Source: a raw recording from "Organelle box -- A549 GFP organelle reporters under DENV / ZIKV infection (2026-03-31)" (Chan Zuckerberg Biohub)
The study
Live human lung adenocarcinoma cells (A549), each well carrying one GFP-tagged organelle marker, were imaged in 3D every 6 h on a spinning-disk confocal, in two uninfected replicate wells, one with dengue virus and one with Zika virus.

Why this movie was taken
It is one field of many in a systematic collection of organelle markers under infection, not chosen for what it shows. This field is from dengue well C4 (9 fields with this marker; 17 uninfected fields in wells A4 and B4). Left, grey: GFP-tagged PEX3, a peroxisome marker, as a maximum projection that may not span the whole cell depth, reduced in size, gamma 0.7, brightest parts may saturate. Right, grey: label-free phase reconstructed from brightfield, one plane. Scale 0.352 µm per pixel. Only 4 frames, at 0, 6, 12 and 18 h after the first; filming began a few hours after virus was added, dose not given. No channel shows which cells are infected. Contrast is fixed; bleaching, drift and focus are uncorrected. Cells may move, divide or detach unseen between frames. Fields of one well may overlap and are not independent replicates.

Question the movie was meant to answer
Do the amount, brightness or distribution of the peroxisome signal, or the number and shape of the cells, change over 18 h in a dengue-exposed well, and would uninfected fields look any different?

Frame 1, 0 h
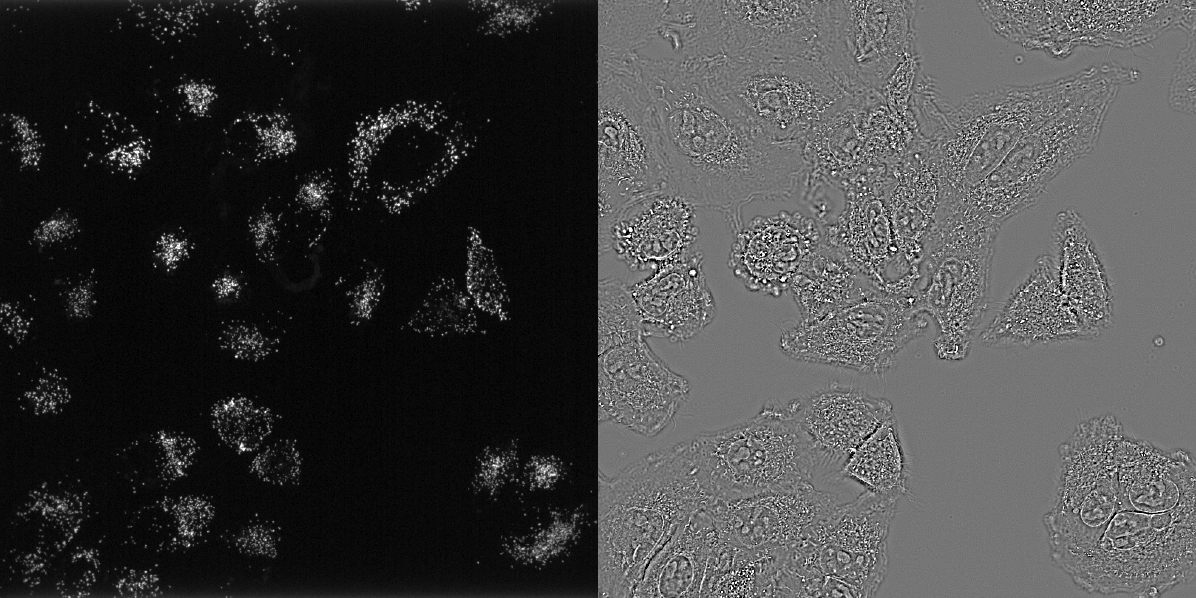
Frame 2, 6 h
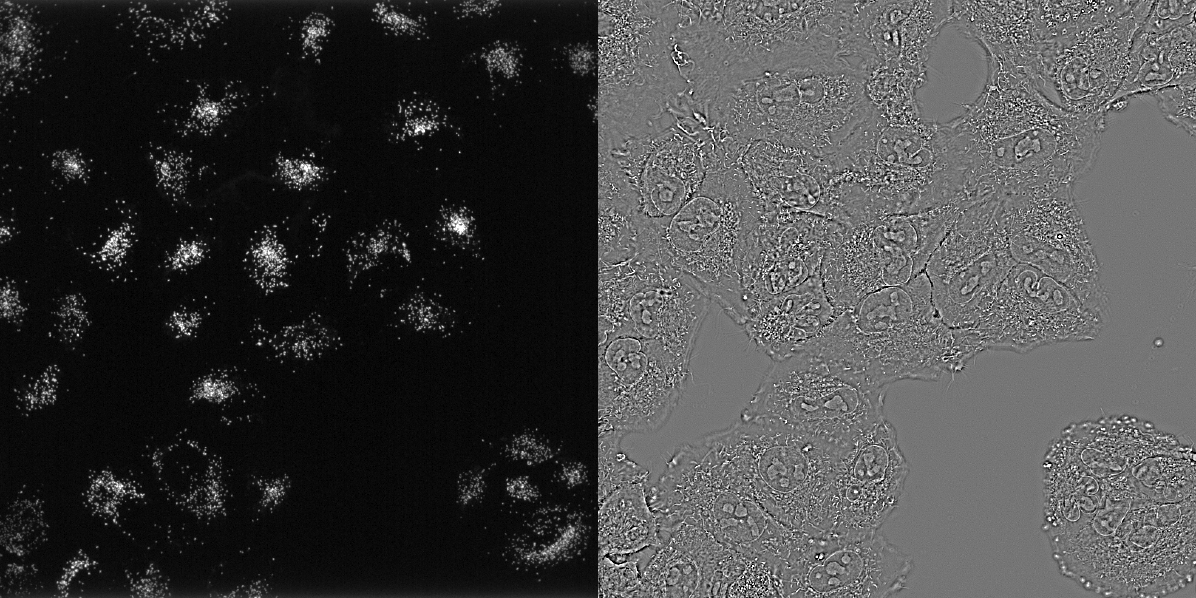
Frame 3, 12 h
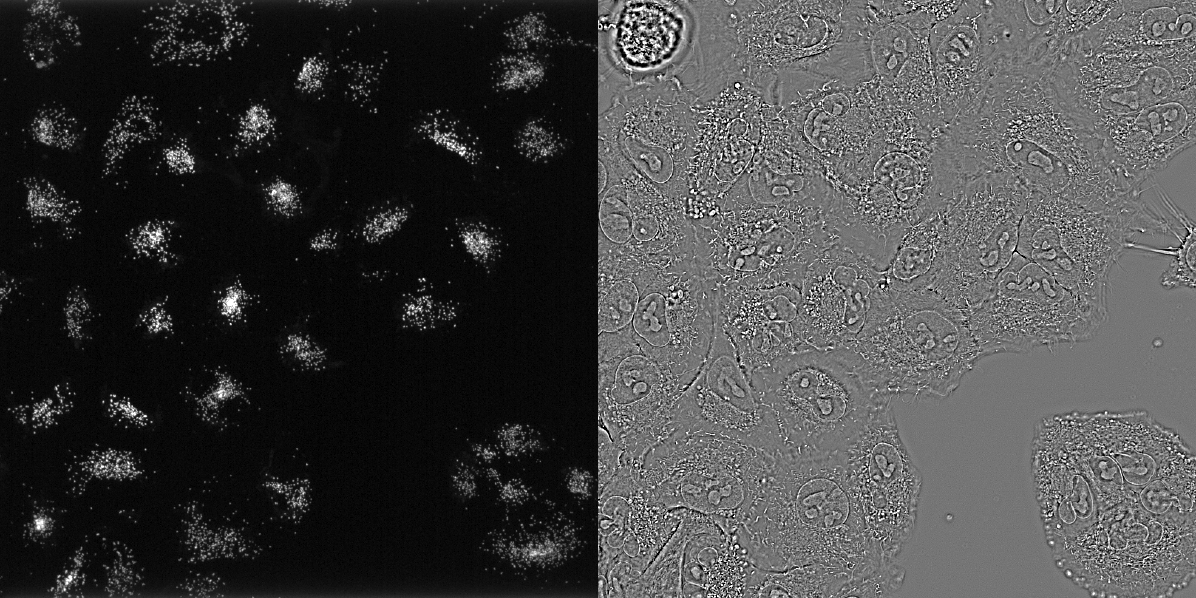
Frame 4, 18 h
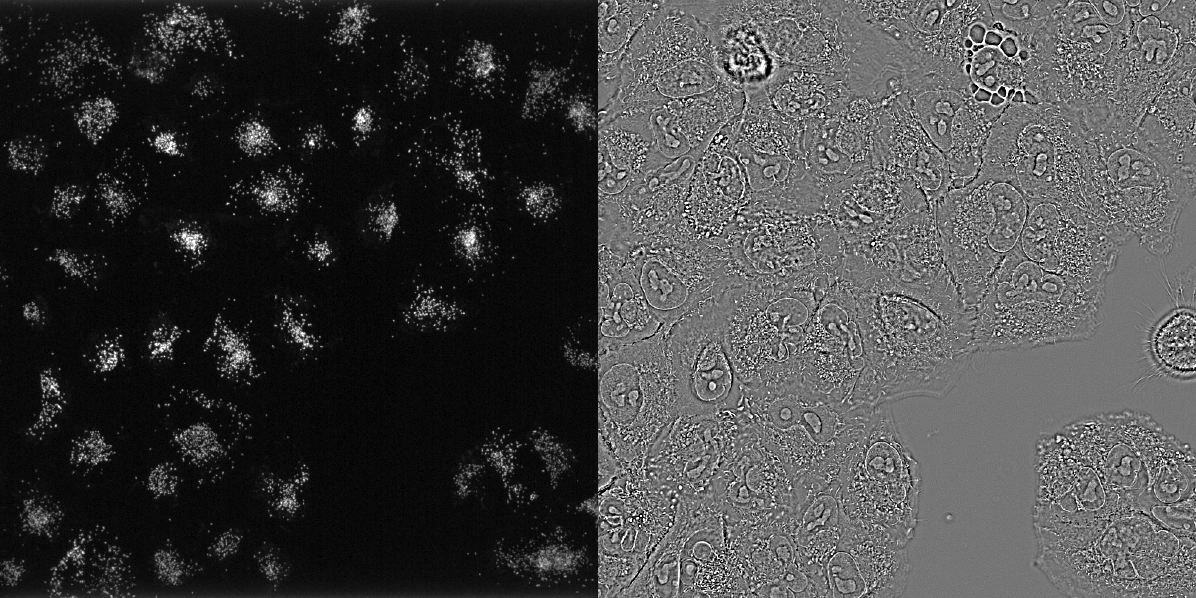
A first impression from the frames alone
A vacuolated cell with an intact nucleus carries few peroxisomes, and a similarly sparse cell was there before the bubbles. At 18 h one cell has large clear bubbles packed around a nucleus that keeps its outline, and only sparse dim PEX3 puncta. A cell with equally few puncta but no bubbles lay nearby at 12 h. If it is the same cell, low PEX3-GFP came before the vacuoles. ER-derived vacuoles are known in Zika-infected cells, and swollen endosomes or macropinosomes would look alike. Low signal could also be weak reporter expression or organelles pushed out of the projected depth. Infection of this cell is unknown.

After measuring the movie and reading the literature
One bubble-filled cell was probably dim beforehand
In a dengue-exposed culture one cell filled with large clear bubbles around an intact nucleus and had weak peroxisome signal, as did a nearby cell six hours earlier that may be the same one, but equally dim cells occur in uninfected wells, so no link between peroxisomes, bubbles and virus is shown.

This rests on one vacuolated cell and one possible precursor. No test of infection, vacuole identity or a second peroxisome protein is possible here, so cause is untested.

The description holds. At 18 h one cell carries a ring of large clear bubbles around a nucleus that keeps its outline and nucleoli. Seven measurable bubbles are 2.8-6.1 µm across. Most PEX3 puncta lie in the granular cytoplasm beside the nucleus. After undoing display gamma, its signal is 0.37 of the field median, third dimmest of 42 detections. Against the word "few", counted puncta are only slightly below the median, 55 against 62, although crowded puncta merge in bright cells. Bright neighbours and the absence of a dimming trend exclude a whole-field artefact. The maximum projection may miss part of a thickened cell and could contribute.

At 12 h a bubble-free cell about 15 µm away has 0.39 of its field median; the two differ by 6-11%, depending on disc size. A neighbour moved similarly, so identity is likely but unproven, about 60-65%: six hours separate the frames and the nucleoli are no unique match. If it is one cell, low signal preceded visible bubbles without a clear further fall. No ancestor could be assigned at 6 h, so loss cannot be told from always low.

Does low PEX3 mean anything? Detections this dim number 11 of 116 in three uninfected fields and 12 of 112 in three dengue fields at 18 h. Looking at each, about 8 and 7 are plausible whole cells, the others fragments or unclear. Dim cells without bubbles sit in the same frame. Conversely, four uninfected cells with one to three vacuoles have ordinary signal, 0.87-2.04 of median, a weak control for a full rosette. No second rosette appeared in five other movies; one in three dengue fields against none in three uninfected fields shows no difference.

My favoured account, inferred, is chance overlap: a weakly expressing cell became vacuolated. Against it, the only rosette cell is among the dimmest in its frame. Infection-driven loss remains possible: capsid-linked peroxisome loss in A549 is published (PMC8874546), and Zika-linked vacuolation is known. Macropinosome-type vacuoles also form in A549 under a drug without virus. Phase cannot separate dilated ER from swollen endosomes.

The record reports none of this, no paper on these data was found, and two searches joining peroxisomes with vacuolation gave no match. What is left as new is the order of events in one possible cell: a real, low-value anecdote that needs denser time-lapse with an infection marker.

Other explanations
1. Flavivirus infection of this cell lowers peroxisomes, then vacuolates it (about 12%). For: peroxisome loss with flavivirus capsid reported in A549; Zika vacuolation known. Against: no infection readout, one cell, no dengue excess of dim cells in 3+3 fields, at most an 11% fall between 12 and 18 h.
2. Vacuoles push peroxisomes out of the projected depth, or thicken the cell beyond the stack (about 15%). The archive's maximum projection may not span the cell, so this could produce the low 18 h value. Against: the candidate precursor was equally dim without bubbles, and uninfected cells with few vacuoles are not dim. Stronger if the two cells differ.
3. Generic stress both lowers PEX3 and vacuolates the cell, without virus (about 10%). No direct evidence for or against.
4. Imaging artefact other than projection depth (about 3%): bright neighbours in the same frame.
Separate question, identity: the two cells are different (about 35-40%), which would remove the claim that dimness came first under any account. Vacuole origin (dilated ER, swollen endosomes, macropinosomes) is untested under all accounts.

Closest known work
PMC8874546 (opened by passages), the nearest: lower peroxisome abundance in A549 expressing Zika capsid, citing losses in dengue-, Zika- and West Nile-infected cells. Same: A549, fewer peroxisomes. Differs: fixed cells with identified capsid expression; the passages read report no vacuoles or timing within one cell.
PMC7508361 (opened by passages): Zika-infected human myoblasts with strong paraptosis-like vacuolation at 48 h; cites Monel et al. 2017 (PMC5470047, not opened). Differs: virus, cell type, no peroxisome measurement in passages read.
PMC9555206 (opened by passages): Zika-infected neural progenitors, 217/247 vacuole-positive. Differs: virus, cell type, no peroxisomes in passages read.
PMC9267113 (opened by passages): Jaspine B causes macropinosome-type vacuoles in A549 without virus. Differs: drug, no peroxisomes in passages read.
PMC8121593 (abstract only): dengue exposure vacuolates monocytic phagocytes. Differs: cell type.
Two searches joining peroxisomes with vacuolation found no direct match. What is left as new is only the order, dimness before vacuoles, in one possible cell.

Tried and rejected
Automated vacuole detection from dark smoothed phase blobs was not specific, so vacuoles were scored by eye in 24 frames; small ones may be missed. Rim segmentation separated only 7 bubbles. The automatic measure for the 12 h sparse cell in a check snapped to a bright neighbour (331,70) and was replaced by the fixed disc in a check. Dim-cell counts first included fragments of larger cells and overlaps; inspecting all 23 reduced them to about 8/11 uninfected and 7/12 dengue, judged by eye, not blind to condition. Two earlier "vacuolated" comparison cells, other5 frame 4 and other2 frame 4 (ratios 1.03 and 1.63), were dropped because their bubbles are bright rather than dark, and ownership was unclear. Cells with fewer than about six puncta are missed by the detector, so the dim tail is underestimated in both conditions. Six of nine dengue and fourteen of seventeen uninfected fields were not opened.

